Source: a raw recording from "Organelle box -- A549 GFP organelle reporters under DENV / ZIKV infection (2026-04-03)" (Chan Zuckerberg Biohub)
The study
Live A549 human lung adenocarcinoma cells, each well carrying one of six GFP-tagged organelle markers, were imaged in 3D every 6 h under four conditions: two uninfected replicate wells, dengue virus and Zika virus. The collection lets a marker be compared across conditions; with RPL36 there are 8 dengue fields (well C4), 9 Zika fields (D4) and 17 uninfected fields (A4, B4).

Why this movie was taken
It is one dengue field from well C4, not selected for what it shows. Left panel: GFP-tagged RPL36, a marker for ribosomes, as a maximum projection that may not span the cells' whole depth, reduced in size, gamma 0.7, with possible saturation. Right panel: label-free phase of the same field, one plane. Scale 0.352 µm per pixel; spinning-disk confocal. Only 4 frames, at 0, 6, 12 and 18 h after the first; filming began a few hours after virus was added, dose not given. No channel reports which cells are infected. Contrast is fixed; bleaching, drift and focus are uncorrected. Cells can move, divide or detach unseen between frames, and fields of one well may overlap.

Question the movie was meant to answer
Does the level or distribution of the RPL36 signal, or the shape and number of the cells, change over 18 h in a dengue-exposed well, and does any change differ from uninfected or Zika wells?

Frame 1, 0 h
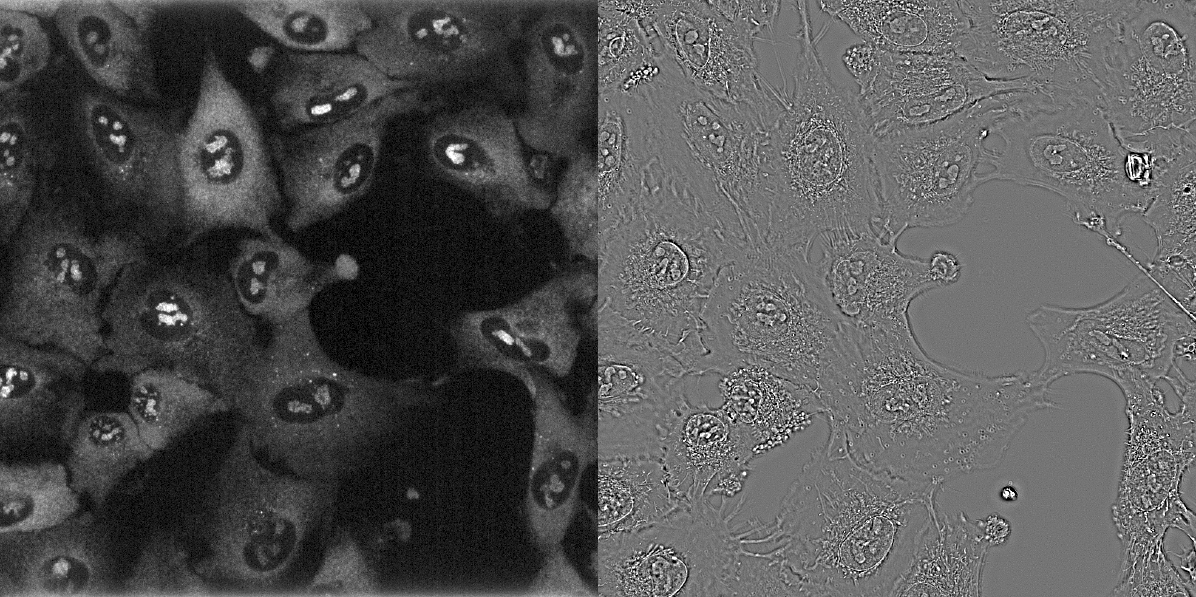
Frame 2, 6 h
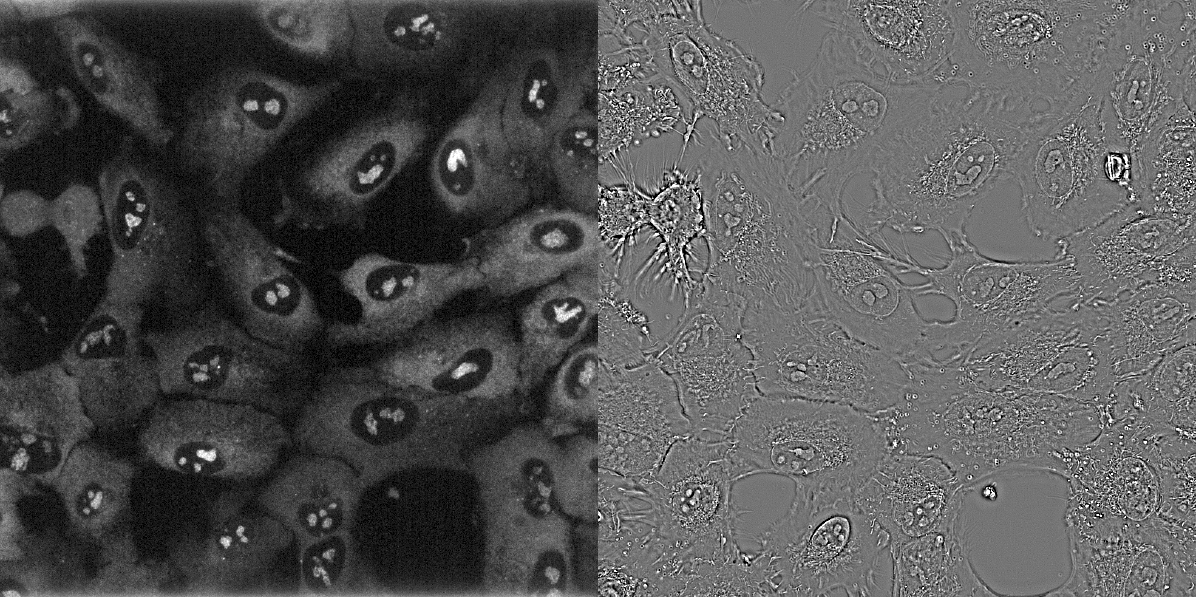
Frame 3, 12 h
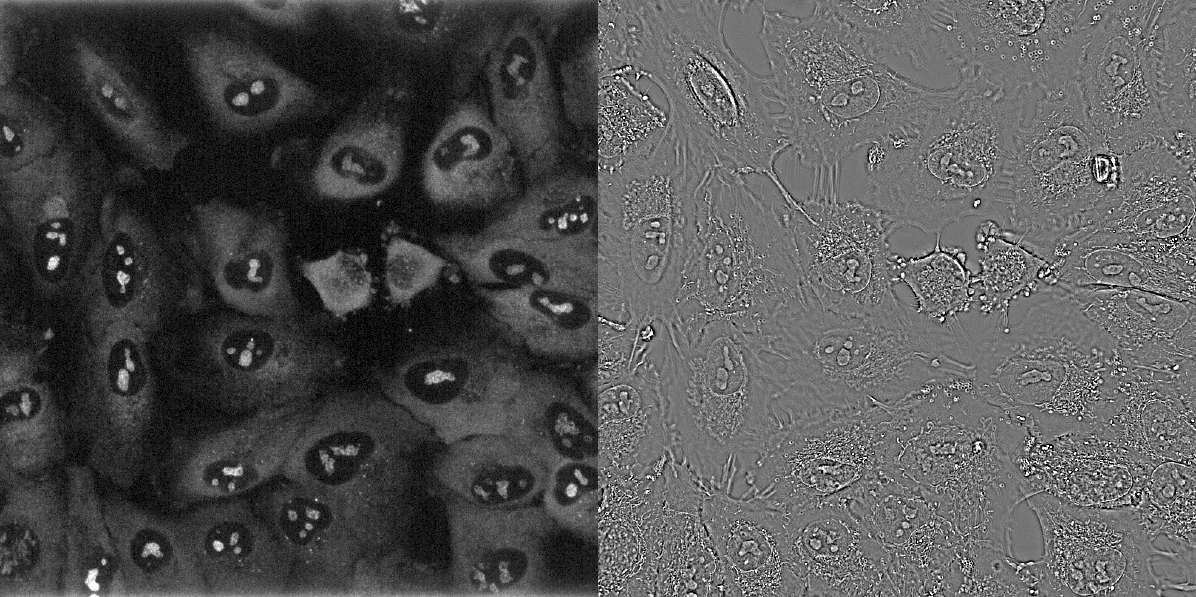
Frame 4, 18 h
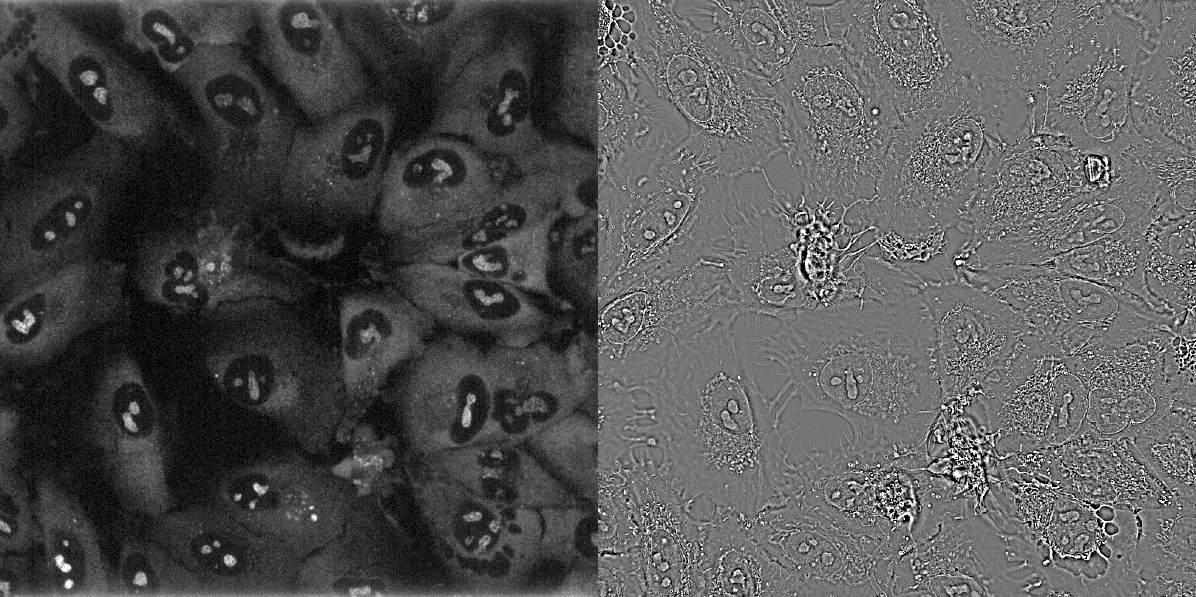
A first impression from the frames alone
Clustered vacuoles exclude RPL36 while the same cell keeps its nucleoli. At 18 h a lower-right cell holds round compartments that are empty of RPL36 and look like a honeycomb in phase, yet RPL36 still fills its nucleoli. A corner cell shows a similar cluster. No cell in the lower-right area had vacuoles at 12 h, so they formed within about 6 h or arrived with a migrating cell. My notes found RPL36-excluding compartments in a Zika field and no comparable clusters in three uninfected fields. Zika is known to swell ER into vacuoles before a paraptosis-like death. The same kind of response to dengue is a guess, and macropinosomes or endosomes are equally possible. Nucleoli persisting beside gross vacuolation would mean that cytoplasmic membranes fail before ribosome assembly does.

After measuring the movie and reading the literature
Honeycomb vacuoles in three dengue-exposed cells
At the last time point, three cells in two of three dengue-exposed fields from one well held clusters of clear compartments poor in a ribosomal protein, and none were seen in two uninfected fields, but what the compartments are and whether dengue caused them is untested.

The tests that would name the cause are missing: no channel marks infected cells, the ER and LAMP1 wells were not available, there are no z-slices, and scoring was by eye and not blind. The field counts, 2 of 3 dengue against 0 of 2 uninfected, have a one-sided chance of 0.3 and show no difference.

What is seen: at 18 h two cells in the main field hold clusters of clear compartments. In the lower-right cell, bright-walled compartments in phase sit on holes in the RPL36 signal. After undoing the gamma, holes measure 0.06-0.09 against 0.22 in cytoplasm on one side and 0.14 on the other, close to nucleoplasm (0.07); a nucleolus reads 0.37. The corner cell's exclusion is partial (0.09-0.125 against 0.21) and its nucleus is out of frame. DENV_2 has one better example at 18 h: roughly 15-20 compartments around a nucleus whose nucleoli are present but look dimmer than neighbours'. That makes 3 cells, 2 with nuclei in view, and none at earlier times. A probable predecessor of the lower-right cell is unvacuolated at 12 h, so formation within about 6 h is likely, but identity is inferred.

Where it is absent: DENV_4, two uninfected fields, and an extra folder of inferred identity. The Zika field has an RPL36-dark cluster without phase walls, possibly a lobed nucleus, so the Zika parallel is insecure.

Could the processing produce it? A maximum projection tends to fill holes, so it is unlikely to create them where cytoplasm lies above or below within the projected slices; it may hide others. Overlapping cells could enclose a gap, which remains possible for the large scalloped lobe, whose GFP equals background. Gamma was undone; saturation and bleaching are negligible. The phase image is one plane, so vacuoles elsewhere in depth would be missed, in controls too. Automatic detectors did not separate conditions.

What is untested: whether the compartments are swollen ER, macropinosomes or endolysosomes, and whether dengue caused them. That membranes fail before ribosome assembly is not supported: nucleolar RPL36 shows the protein is there, not that ribosomes are being made, and no vacuolated cell was followed to death.

The nearest opened paper is a review of Zika's ER-derived vacuolation and paraptosis-like death; dengue also vacuolates blood monocytic cells. What is left as new is three A549 cells in one dengue well, a lead worth blind scoring in all fields and the ER and LAMP1 wells.

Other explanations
(a) Sporadic vacuolation unrelated to dengue (stress, crowding, dying neighbours): about 45%; 0 of 2 control fields (0 of 3 with other8) cannot exclude it. Debris or rounded cells lie near the lower-right cell. (b) On identity, a separate question from cause: dilated ER versus macropinosomes/endolysosomes cannot be told apart; a drug gives macropinosome vacuoles in A549 (PMC9267113, abstract only). (c) Gaps between overlapping cells: about 10% for the round compartments, about 35% for the large lobe (0.060 versus background 0.026-0.066). (d) Lipid droplets: unlikely at these sizes; the DENV_4 left-edge cluster may be droplets. (e) Bleaching, saturation, display: unlikely, because holes register with phase and levels are stable. Focus not measured. (f) Zika parallel: the ZIKV_5 dark cluster has bright specks inside and no phase walls; it may be a lobed or fragmented nucleus or lie out of the phase plane, so it is not counted.

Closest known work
Nearest opened: PMC6971992, a review reporting, from Monel 2017, that Zika-infected cells form extensive ER-derived vacuoles and die by a paraptosis-like route. Same: large vacuoles in flavivirus-exposed cells. Differs: Zika, ER origin and death shown. Monel 2017 itself (PMC5470047) could not be opened, so whether it tested dengue is unknown to me. PMC7508361 (opened): Zika-infected myoblasts with paraptosis-like vacuolation by EM. PMC8121593 (opened; abstract): dengue exposure vacuolates monocytic phagocytes in whole blood, without further replication at one day; same virus, other cells. PMC9555206 (abstract only): heparin blocks Zika vacuoles in neural progenitors. PMC2045667 (abstract only): dengue triggers an unfolded protein response in A549. Left as new, if real: three dengue-exposed A549 cells with RPL36-poor vacuoles, two with visible nucleoli.

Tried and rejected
Three automatic detectors failed and none supports a dengue effect. Closed-rim labelling: 18 h hits DENV_5 3, DENV_4 1, DENV_2 2, ZIKV_5 0, uninfected 0, but it found only 2 of roughly 15-20 visible vacuoles in the control cell and single spots at 0 h in DENV_4 and ZIKV_5. Paired blobs, strictest setting, 18 h: DENV_5 55, DENV_4 48, DENV_2 36, ZIKV_5 88, UN1_3 14, UN2_2 43, other8 12; overlaps control UN2_2. Radial rim score, middle setting, 18 h: DENV 117, 113, 109; ZIKV 135; UN1_3 118, UN2_2 103, other8 68; no separation. Both rise with time in every condition. Field comparison therefore rests on my unblinded eye. Right-edge cells in DENV_5 and DENV_2 with small phase-dark spots but no clear GFP holes were not counted. The DENV_2 'gap' reference in a check was placed on a cell and is ignored.

